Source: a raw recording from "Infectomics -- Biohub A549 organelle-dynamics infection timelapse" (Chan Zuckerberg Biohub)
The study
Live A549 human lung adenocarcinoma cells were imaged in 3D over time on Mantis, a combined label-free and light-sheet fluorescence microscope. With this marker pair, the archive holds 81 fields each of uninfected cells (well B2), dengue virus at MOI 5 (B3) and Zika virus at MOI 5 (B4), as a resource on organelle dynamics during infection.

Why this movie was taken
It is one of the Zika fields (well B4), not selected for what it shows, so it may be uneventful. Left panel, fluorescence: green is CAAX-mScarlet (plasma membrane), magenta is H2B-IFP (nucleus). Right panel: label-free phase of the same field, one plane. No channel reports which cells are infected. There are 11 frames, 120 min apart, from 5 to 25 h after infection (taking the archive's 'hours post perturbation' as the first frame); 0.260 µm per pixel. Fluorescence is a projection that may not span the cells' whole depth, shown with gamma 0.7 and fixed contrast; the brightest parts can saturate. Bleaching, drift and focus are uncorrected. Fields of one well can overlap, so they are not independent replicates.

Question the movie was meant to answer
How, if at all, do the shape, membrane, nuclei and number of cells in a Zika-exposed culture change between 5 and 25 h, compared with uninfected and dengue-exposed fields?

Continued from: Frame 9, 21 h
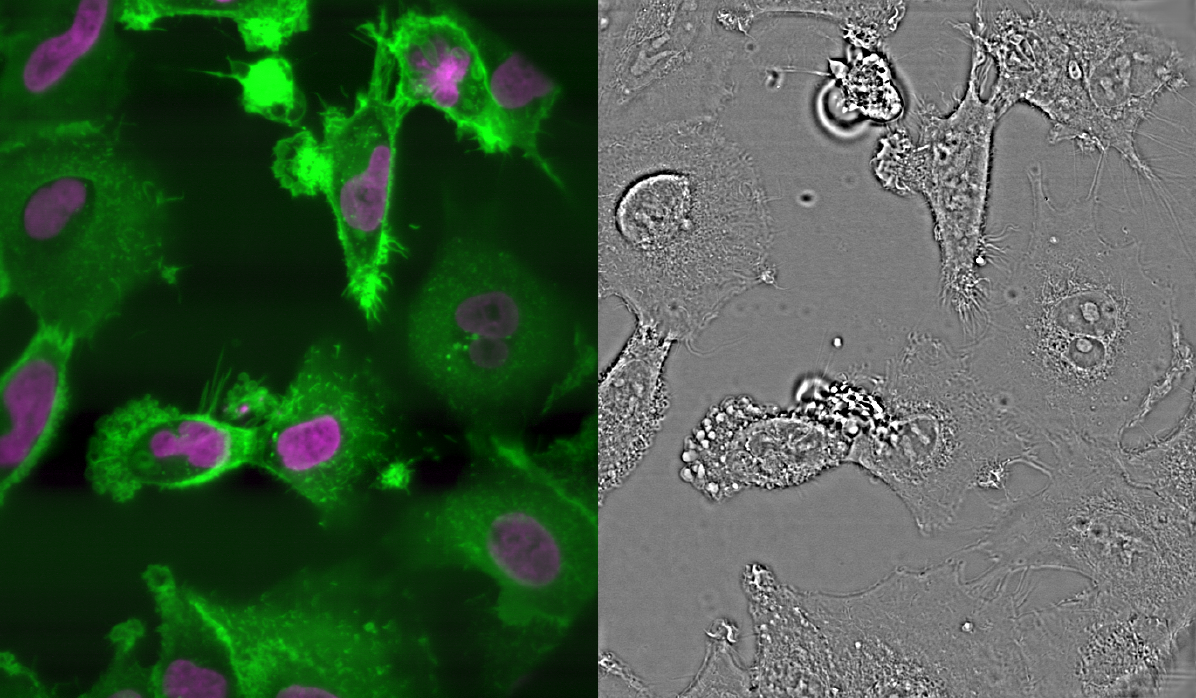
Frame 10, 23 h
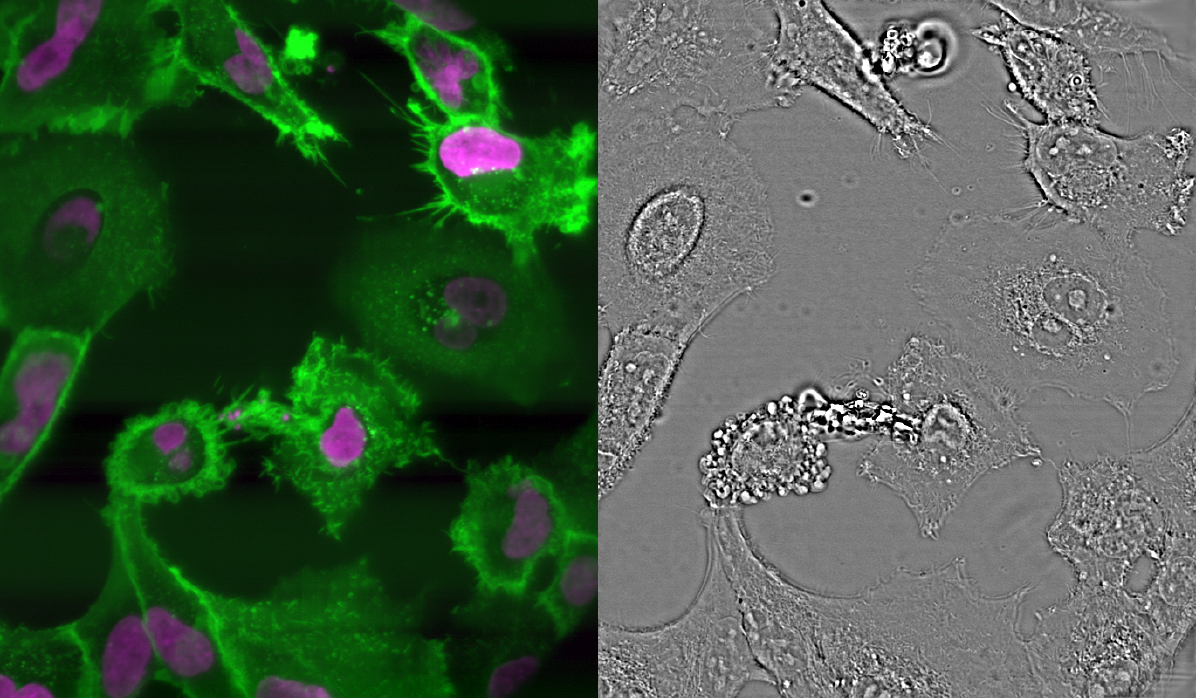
The migrant loses its broad junction with its neighbour and contracts again, so their 21 h reunion was short-lived. Refractile blebs now surround it instead of gathering at one side, and its H2B appears as two small patches within a larger nuclear outline in phase. Rounding has probably lifted much of the nucleus out of the imaged depth, as with the dim plate of the rounded mitotic cell at 5 h; chromatin has not fragmented, so death is not shown. The corpse between them is drawn into a strand with several H2B fragments, reaching over the neighbour's body, where pulling or engulfment would look alike. That neighbour becomes spiky and its nucleus narrower, and a lower-right cell also contracts, so stress is spreading or recurring without a proven new death.

A bright-H2B cell, newly arrived or a rounded-up neighbour, has a flat-sided nucleus against a round granular body bordered by CAAX puncta. Clustered, Zika-remodelled ER could press on the nucleus this way, since replication vesicles gather on one side of the nucleus in A549 cells by 24 h (PMC13288479); an ordinary centrosome-Golgi area could too. The binucleate cell gathers CAAX puncta beside the cleft between its nuclei, probably endosomes or Golgi-derived vesicles. The left cell's H2B-poor area widens again, and is filled with granular material in phase.

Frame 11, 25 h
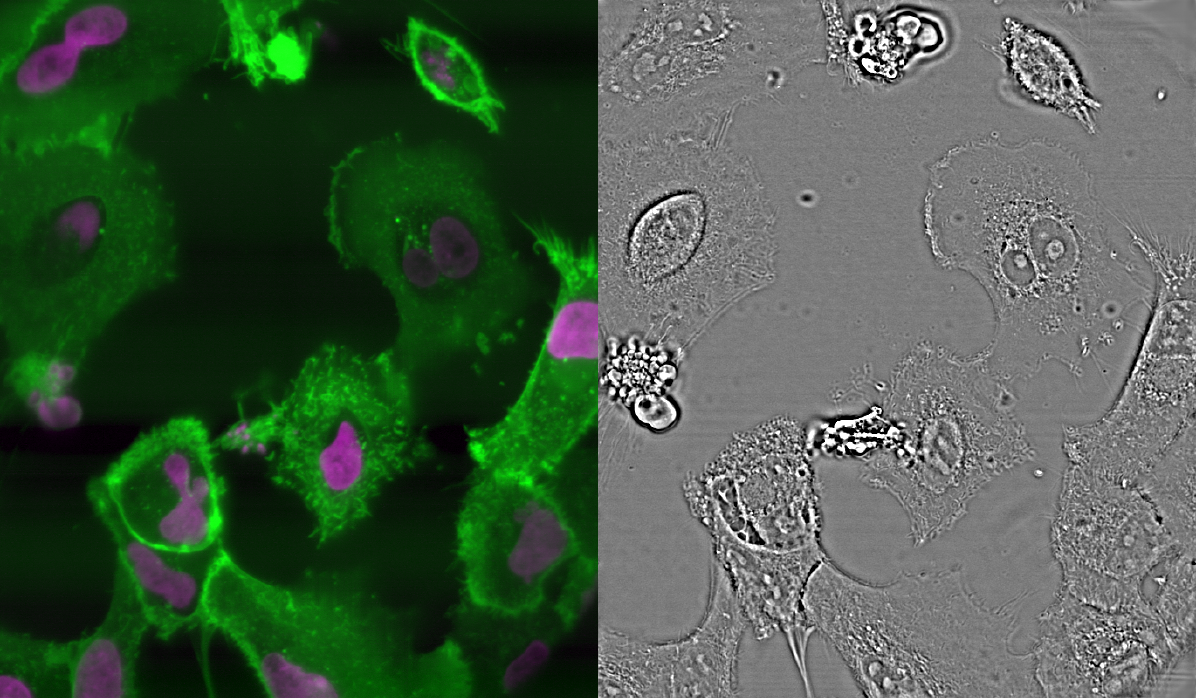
One more cell probably dies by apoptosis, while the migrant survives. The dead cell lies below the left cell and is probably the kidney-nucleus cell that crawled there by 15 h. It is replaced by refractile blebs and rounded H2B fragments beside a balloon, so a lobed nucleus preceded this death, though others with lobed nuclei live on.

The migrant respreads with a lobed, well-filled nucleus, confirming that its chromatin was intact; the two cells swapping places is a less likely alternative. Its smooth, CAAX-rich contour presses on the lower neighbour, whose nucleus lies just outside. Inside that contour, phase-dark chambers partly surround the nucleus and a round granular body, and no CAAX-rich membrane lines their inner side. This fits large vacuoles within one cell better than one cell engulfed by another.

The bright-H2B cell breaks from its upper partner and crawls about 53 µm, trailing retraction fibres; CAAX-rich scraps nearby may be membrane it left behind. The partner is left narrow, contracted and dim in H2B. The binucleate cell extends a ruffled front into the clearing, and its puncta thin out. The left cell's H2B-poor, granular area persists.

No mitotic figure was evident after 5 h. Deaths, vacuoles and unstable contacts fit Zika stress, but nothing here reports infection.

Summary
A549 cells balance actin-driven spreading, adhesion and cortical contraction, and this culture moved from closing its gaps to breaking contacts and losing cells. At 5 h a sparse, attached culture held one mitotic cell and a probable daughter pair. From 7 to 11 h the cells crawled and respread, and by 11 h they formed a nearly continuous right-hand sheet. From 13 to 17 h individual cells left the upper group, probably moving about 50 µm per interval and trailing CAAX-positive retraction fibres, as if rear adhesions released slowly. At 17 h neighbours that had lost contacts contracted and blebbed; at least one later respread, so this was not always commitment to death. Two cells had probably died by apoptosis by 19 h and a third, probably the kidney-nucleus crawler, by 25 h. Survivors kept moving, touching corpses and remaking unstable contacts, many with lobed nuclei cupping granular cytoplasm. Zika's perinuclear replication could contribute, but nothing here shows which cells were infected.

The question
The movie answers it partly. Cells cover about 61% of the field at 5 h, 77% at 15 h and 68% at 25 h, when many are isolated, spindle-shaped or contracted. In all five comparison fields viewed (two uninfected, one dengue, two Zika), final coverage reached 87–97%, with no such late retreat. The loss of spreading is therefore particular to this sparse field, not general to Zika. Intact nuclei number roughly a dozen at both ends, while the uninfected fields rose from 11 to about 14 and from 15 to about 18; cells crossing edges make such counts weak. No mitosis was seen after 5 h, but another Zika field held a dividing pair at 21 h, so Zika exposure did not abolish division. Corpses with H2B fragments appear here, in another Zika field and in the dengue field, and none was clear in the sampled uninfected frames. Apoptosis by 25 h is early for Zika in A549 cells (PMC6912272). Deformed nuclei are commoner late here, and to a lesser degree in another Zika field, than in uninfected fields, but a notched nucleus at 5 h shows they are not necessarily viral. H2B dims to a similar extent without virus, so bleaching explains much of it. A few fields cannot establish a rate.

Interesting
1. Several nuclei are indented around a round granular body in phase: the kidney-nucleus cell at 11 h, the migrant at 19–25 h and the bright-H2B cell at 23 h; the left cell's recurrent H2B-poor area is also granular. A second Zika field holds similar cells. By 24 h about 80% of Zika-infected A549 cells have replication vesicles clustered on one side of the nucleus (PMC13288479), which fits the late cases. A centrosome-Golgi area, or a nucleus tilted out of the imaged depth, remains possible. Confidence is moderate in the bodies, low in their viral identity. NS3 or dsRNA, ER and Golgi staining in 3D would distinguish them.

2. At 25 h phase-dark chambers partly surround the migrant's nucleus inside its smooth CAAX contour, and a rounded cell in another Zika field shows the same. An engulfed living cell should carry its own CAAX membrane inside the chamber, and none is seen, so vacuoles of ER or other internal origin are more likely than entosis. Confidence is low to moderate. ER-lumen and endosome markers with full-depth stacks would test it.

3. The binucleate cell keeps two unequal nuclear bodies and gathers CAAX puncta near their cleft at 21–25 h. An earlier division error, with endosomes or Golgi vesicles at a shared centrosomal region, is moderately likely; a viral compartment is less so. An uninfected field also holds a cell whose two nuclei stay joined by an H2B bridge and draw together, so such errors arise without virus. Centrosome, Golgi and viral-envelope staining would separate these.

